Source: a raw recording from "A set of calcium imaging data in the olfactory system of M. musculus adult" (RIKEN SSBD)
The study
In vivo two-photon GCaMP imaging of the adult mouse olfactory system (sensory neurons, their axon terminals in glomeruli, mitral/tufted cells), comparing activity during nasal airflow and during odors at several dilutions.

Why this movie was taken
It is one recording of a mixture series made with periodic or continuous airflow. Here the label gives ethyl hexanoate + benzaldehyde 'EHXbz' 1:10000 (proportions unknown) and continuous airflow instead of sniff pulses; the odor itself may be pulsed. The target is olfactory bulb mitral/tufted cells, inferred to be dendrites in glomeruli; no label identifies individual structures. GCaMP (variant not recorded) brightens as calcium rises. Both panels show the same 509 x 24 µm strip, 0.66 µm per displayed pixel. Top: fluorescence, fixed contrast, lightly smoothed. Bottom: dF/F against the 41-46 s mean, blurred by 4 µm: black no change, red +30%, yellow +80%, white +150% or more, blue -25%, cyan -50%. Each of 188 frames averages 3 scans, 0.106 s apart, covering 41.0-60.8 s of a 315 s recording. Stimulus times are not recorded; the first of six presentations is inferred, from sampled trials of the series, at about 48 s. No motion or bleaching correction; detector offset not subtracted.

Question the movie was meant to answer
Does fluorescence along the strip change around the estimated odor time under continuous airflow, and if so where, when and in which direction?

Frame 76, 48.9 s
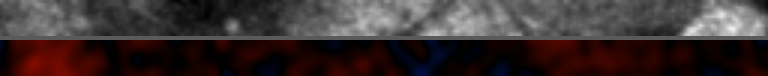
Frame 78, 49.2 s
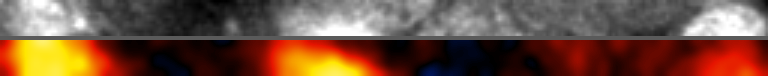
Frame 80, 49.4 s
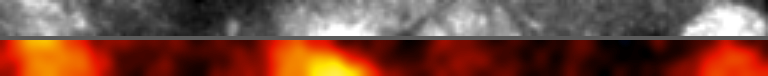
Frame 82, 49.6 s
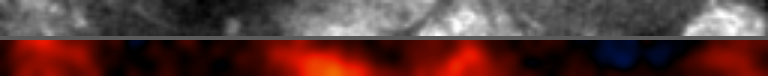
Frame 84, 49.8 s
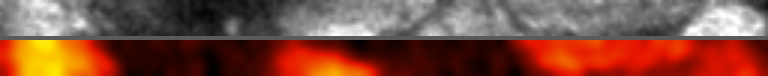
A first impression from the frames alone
The second surge splits the domains into three groups: a shared mild reduction, a strong enhancement and a near-loss. Measured peaks fall by a similar fraction from surge one to surge two in the first domain (about 80 to 67%), the second domain's core (about 85 to 70%) and the brightest glomerulus (about 38 to 33%), a ratio of roughly 0.82-0.87 in each. The neuropil beside the brightest glomerulus instead more than doubles (about 14 to 32%), and the mid-strip tufts drop from about 30% to about 10%. An uncorrected detector offset largely cancels in a within-domain ratio, so the split is better supported than the absolute values. Inference: one weaker common input could explain the first group. The other two need something extra, such as facilitation or disinhibition in the neuropil and adaptation or feedback inhibition in the mid-strip glomerulus. A different odor concentration acting through receptors of different sensitivity could also contribute.

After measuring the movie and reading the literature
Neighboring smell areas change differently between odor bursts
When two odor-driven bursts about 0.7 seconds apart reached a mouse's olfactory bulb in steady airflow, three areas answered slightly less the second time, one middle area answered about a third as strongly, and one neighboring area answered about twice as strongly, a kind of difference already known for repeated sniffs.

What cannot be tested comes first: the files hold only the first of six presentations, without stimulus record or sensory input. So the check the first reader asked for, ratios over all presentations, cannot be run, and no mechanism is tested.

Two odor-driven surges about 0.74 s apart cross this strip of bulb. The reader's numbers hold. From first to second peak A, B and the bright glomerulus G give 0.85, 0.82 and 0.88; the neuropil beside G (NP) gives 1.9-2.5; the mid-strip falls from 29 to 9.5%. NP grows in 8 of 8 blocks, far beyond baseline variation, and in integrated signal. Averaging three scans could change a brief peak by at most 1.3-fold in simulation. Clipping and motion are negligible in this movie. G's interval includes 1, and integrated ratios for the 'shared' group spread from 0.68 to 0.81.

Across four movies the parts repeat differently. NP enhancement appears in 2 of 4, both continuous flow; in periodic flow it is 0.88 and 0.60. The mid-strip drop appears in 3 of 4 (0.33, 0.39, 0.29), once windows follow A's peaks; the exception is 0.80, within background. A and G fall in 4 of 4 by point estimate, some intervals touching 1. B is mildly reduced in 2 of 4 and drops to about 0.6 in the other two. The exact three-way split is therefore 1 of 4, and the claim narrows to: domains change by different factors, and NP can grow while its neighbor G does not.

The cause is open. I had read NP as early excitation cut short by inhibition. Measurements mostly disagree: NP never drops below baseline noise between surges in 4 of 4, and it decays faster than A in only 6 of 8 surges, than G in 5 of 8. It does peak before A in the first surge in 4 of 4 and rises slowly after the odor in 4 of 4, stronger in continuous flow. Input-level explanations are at least as likely. A sharper second onset does not suffice, because NP also grows where A's onsets are equally steep. Small first NP responses accompany enhancement (13-22 against 35-64%), so response size is a live alternative to airflow mode.

The nearest opened paper, Moran 2021, reports facilitating, adapting and suppressive glutamate responses over successive inhalations, varying by glomerulus, with calcium following; blockade modestly alters these. What remains new is the case of two odor bursts in steady flow and the possible dependence on airflow mode, confounded by image plane, interval and single presentations. The source paper was not found (searches 6, 8, 13, 18, 20).

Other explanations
1. Split already in sensory input: receptor adaptation, or a changed concentration or component ratio in the second burst, acting on receptors of different sensitivity. For: glutamate imaging shows the same variety at input; stimulus unrecorded. Against: none decisive; a plain common weakening would not raise NP. About 50%, overlapping the best explanation.
2. Sharper second onset favors NP. For: in the main movie A rises 11, 61, 79 then 17, 64. Against: in BZehx continuous A's first rise is as steep (5 to 62, then 21 to 62) and NP still grows. About 15%.
3. First NP burst was small by chance, or its size sets the direction. First peaks are 13-22% in the two enhancing movies and 35-64% in the others. One presentation each, so not testable. About 25%.
4. Frame averaging: up to 1.3-fold simulated, and integrated NP ratios remain 1.38-1.96. Sole cause about 5%.
5. Motion, focus, saturation, offset: about 3%.
6. Mid-strip drop is chance overlap with ongoing activity: each of three movies exceeds its whole baseline distribution, but BZehx continuous does not. About 15%.
7. Scatter from G into NP: NP peaks earlier than G and changes oppositely in the main movie. About 2%.

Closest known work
PMC8059884 (Moran 2021; passages opened), nearest. Same: successive inhalations give facilitating, adapting and suppressive responses that vary between glomeruli, odorants and concentrations; calcium follows glutamate; higher concentration brings adaptation in strong and recruitment in weak glomeruli. Differs: inhalations, mainly glutamate, longer odor, averaged trials.
PMC8578712 (passages opened). Same dynamics; receptor blockade reduces adaptation or enhances facilitation. Differs: glutamate, pharmacology.
PMC6597857 (passages opened). Early brief responses of CCK tufted cells, inhalation-linked suppression. Differs: no pulse ratio.
PMC5719977, PMC8127944, PMC4672005: search openings only, not checked.
Left as new: the pattern for two odor bursts in steady airflow, and an NP change whose direction differs between the two airflow modes in four single presentations.

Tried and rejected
One ratio for all domains: rejected in both continuous movies. Stable three-way grouping: rejected, 1 of 4 movies. My first mid-strip ratios for periodic flow (0.61, 0.60) were wrong: the windows caught the first peak's tail or a later event; aligned windows give 0.39 and 0.29. My first reading that NP dips below baseline between surges: rejected, within noise in 4 of 4. Clipping, motion, offset and frame averaging as sole causes: rejected for the main movie. In EHXbz periodic two frames in surge 1 give large apparent shifts (frames 78-79), unexplained, so its surge-1 values carry that caution; 0 such frames in the other three. Label check: power near the 0.6 s rhythm in A before odor is 0.86 and 0.90 in the periodic movies, 0.16 and 0.11 in the continuous ones; G in the main movie keeps 0.39.

